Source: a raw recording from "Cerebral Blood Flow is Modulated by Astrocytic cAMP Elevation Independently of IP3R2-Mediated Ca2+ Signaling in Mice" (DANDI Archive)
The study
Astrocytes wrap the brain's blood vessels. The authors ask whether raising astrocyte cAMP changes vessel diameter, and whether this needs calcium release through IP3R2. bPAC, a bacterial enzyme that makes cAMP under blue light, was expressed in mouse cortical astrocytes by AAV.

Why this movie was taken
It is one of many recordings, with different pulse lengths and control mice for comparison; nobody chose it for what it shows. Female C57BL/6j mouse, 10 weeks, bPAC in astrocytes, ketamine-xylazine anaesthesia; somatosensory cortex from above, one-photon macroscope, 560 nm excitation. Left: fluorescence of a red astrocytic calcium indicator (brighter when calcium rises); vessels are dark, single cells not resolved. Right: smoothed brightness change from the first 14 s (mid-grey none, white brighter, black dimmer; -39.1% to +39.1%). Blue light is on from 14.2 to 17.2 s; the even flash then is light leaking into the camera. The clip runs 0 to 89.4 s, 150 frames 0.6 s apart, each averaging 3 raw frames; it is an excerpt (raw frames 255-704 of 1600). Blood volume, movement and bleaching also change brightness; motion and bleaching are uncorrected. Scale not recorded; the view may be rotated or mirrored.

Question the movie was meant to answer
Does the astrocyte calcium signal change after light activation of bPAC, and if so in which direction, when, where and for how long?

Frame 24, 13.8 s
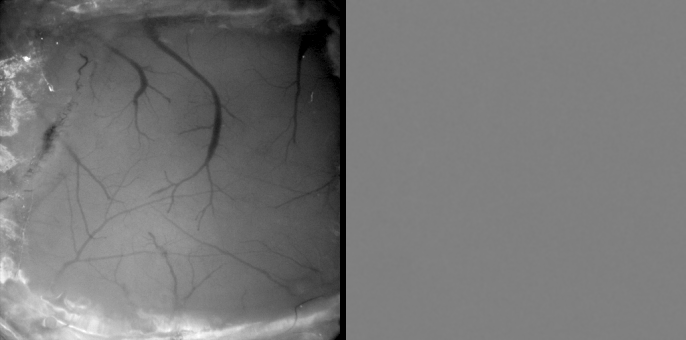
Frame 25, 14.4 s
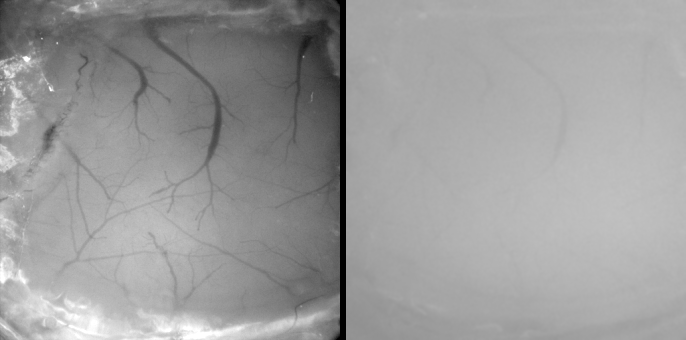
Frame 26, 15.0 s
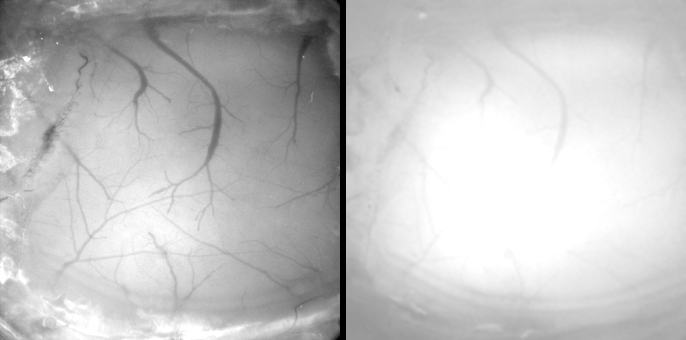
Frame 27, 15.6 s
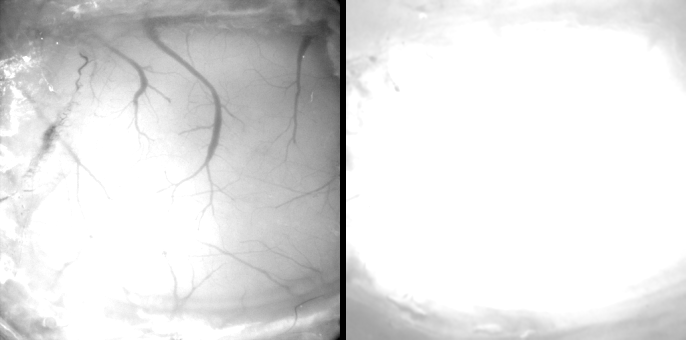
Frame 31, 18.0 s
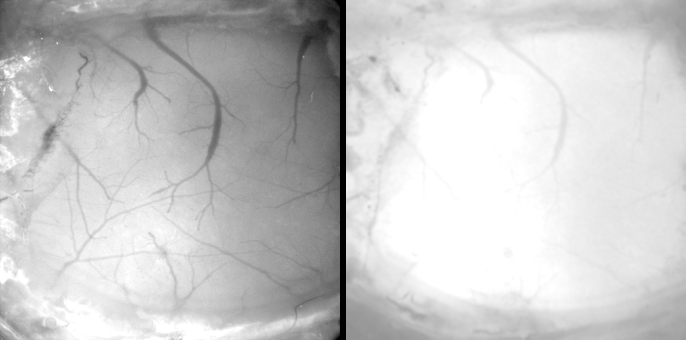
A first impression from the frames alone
Astrocyte calcium signal rises within about a second of bPAC activation across the whole sheet. Frames: after a flat baseline the light leak adds one even step at 14.4 s. A differently shaped signal then builds at 15.0 and 15.6 s and remains far above baseline at 18.0 s, after the light is off. Inference: cAMP made inside astrocytes appears to reach calcium release quickly, without a receptor agonist being applied. Established: IP3R2 release is usually assigned to Gq signalling, and PKA can potentiate it. The speed is notable, because a chain of cAMP build-up, PKA and release might be expected to take longer. Alternatives are fast Epac or PLC signalling, a cAMP-gated calcium influx, a signal returning from neurons, or a small photoactivation artefact of the red indicator.

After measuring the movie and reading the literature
Astrocyte calcium climbs about a second after light
In three of three mice whose astrocytes make the messenger cAMP under blue light, the astrocyte calcium signal brightened within about one to two seconds and faded over tens of seconds, while the one control mouse available, given shorter flashes, showed no such brightening.

The decisive control, a 3 s pulse in mice without bPAC, was not available, and the two control movies turn out to be one mouse. With that said, the brightening itself is secure: it appears in 4 of 4 bPAC recordings from 3 of 3 mice, and in neither recording of the one control mouse.

Astrocyte calcium is usually credited to Gq-coupled receptors, with cAMP as a separate arm (established knowledge). In vivo, noradrenaline's calcium effect was blocked by an alpha-1 blocker and its cAMP effect by a beta blocker (PMC6981284). A calcium rise from cAMP alone is therefore worth checking.

On the dim, unsaturated side of the main movie, brightness steps up 18% with the light, climbs to about 60%, and is still 32% above baseline at 18.0 s. The first step is leak, of similar raw size in bPAC and 1 s control recordings. Without it, successive frames read 0, 19, 37 and 41%, and the signal halves by 19.8 s. All 98 readable tiles of 156 take part; the clipped centre cannot be measured during the pulse.

The best comparison is the 1 s pulse. By the first unlit frame the control is at -0.7% and the bPAC mouse at +26%, where it rises further in 156 of 156 tiles. One 3 s mouse also rises after light-off, in 98 of 150 tiles; the other two 3 s recordings fall everywhere. Photoswitching of a red indicator fits poorly with a lagged or continuing rise, but one control mouse with unproven indicator leaves it at about 10%. Blood volume should darken the image; the vessel comparison is mixed and does not help.

The claim of speed needs trimming. Onset within about 1.2 s is clear in two of three mice; the third shows under 2% then and peaks at 18.0 s. The leak hides the first 0.6 s. A delay of 0.6 to 2 s leaves PKA, Epac, calcium entry and neurons all possible, and nothing here tests IP3R2.

Processing could not have made it. Averaging three raw frames can blur a step over one 0.6 s frame, not build a ramp over three and a tail over many; the numbers come from the left panel, not the smoothed one. Bleaching goes downward. The excerpt hides what happened before raw frame 255 but has a flat baseline.

The record shows the authors ran this experiment with controls and knockouts; I could not read the paper. The nearest one opened, another light-driven cyclase in cortical astrocytes (PMC12554215), reads synapses and blood flow. The calcium rise is most likely the authors' own result; only the spread of delays may be unreported.

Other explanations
(1) Light leak: explains the frame-25 step and part of the drop at light-off, not the rest. The 1 s control is at -0.7% by frame 27, against +25.8% in the same region of the 1 s bPAC movie. Excluded as full cause. It could explain the third mouse's +110 units at frame 26 if frame 25 was only partly lit, but not +866 in the main movie.
(2) Blue-light photoswitching of the indicator: known for mApple-based indicators (PMC4846379); the record does not name this one. Against: no afterglow in the control mouse at 1 s; a lagged rise in one mouse; rise after light-off in 2 of 4 recordings. For: only one control mouse, its baseline much brighter (8,807 against 4,365-5,103 raw), its indicator function unproven, no 3 s dose. About 10%.
(3) Blood volume: added blood should darken the image at 560 nm (established knowledge), so it is unlikely to give +40% in 2 s, though it may shape the tail. The vessel comparison does not decide: as a fraction of its own baseline, vessel brightens less than tissue throughout in main and the 1 s movie, about equally in the second mouse, and slightly more in the third (30.2 against 29.6%). About 3%.
(4) Movement: 0.05 px or less in the main movie; 0.45 px at frame 30 in one other movie. Excluded for the main movie.
(5) Calcium rise secondary to neurons or released transmitter, after bPAC: not tested; a contributing route at perhaps 15-20%, within the best explanation.
(6) Red reporter responding to pH or cAMP instead of calcium: label and subject id Ca8 argue against; not tested.

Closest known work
Nearest opened paper: PMC12554215 (opened in part). Same: a light-driven adenylyl cyclase (DdPAC) in mouse cortical astrocytes, with IP3R2 knockouts. Differs: reads synaptic potentiation, phosphoproteins and blood flow; potentiation survived IP3R2 loss and CalEx; I saw no measurement of astrocyte calcium after cyclase activation in the passages read. Left as new against it: the calcium rise and its delay, which are probably Vittani et al.'s own result (record only).
PMC6981284 (passages): in vivo cortical astrocytes; noradrenaline-evoked calcium blocked by prazosin, not propranolol, and cAMP the reverse. Receptor-driven.
PMC13355343 (passages): olfactory bulb astrocytes, mostly calcium driving cAMP.
PMC5544736 (passages): bPAC with a red cAMP indicator in HeLa cells; the indicator in cortical astrocytes with drugs.
PMC13360413 (passages): bPAC with cAMP and calcium multiplexing in cultured cells.
PMC4846379 (passages): photoswitching of red indicators.
PMC10487464 (abstract only): optogenetic Gq raises astrocyte calcium.
PMC2408587 (abstract only): cAMP potentiates InsP3-evoked calcium release in blowfly glands.

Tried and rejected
Counting the two controls as two animals: rejected, they show the same window. Vessel-against-tissue as evidence against blood volume: an absolute comparison favoured it in three of four movies, but vessels start dimmer, and the fractional comparison is mixed. Continued rise after light-off as a general feature: rejected, 2 of 4 recordings. Central amplitude during the pulse: clipped. Light-off drop as a second leak estimate: it agrees in the main movie (883 against 861; 622 with decay extrapolated), less well in the other 3 s movies (675 against 744, 617 against 859), as expected if the signal changes between those frames; leak-subtracted values during light are therefore uncertain by roughly 5% of baseline. Full leak subtraction in the 1 s movie at frames 26-27: over-subtracts; 48% used at frame 26, taken from the control. A travelling wave: no clear moving front at 0.6 s. Raw 0.2 s frames for finer latency: not available.

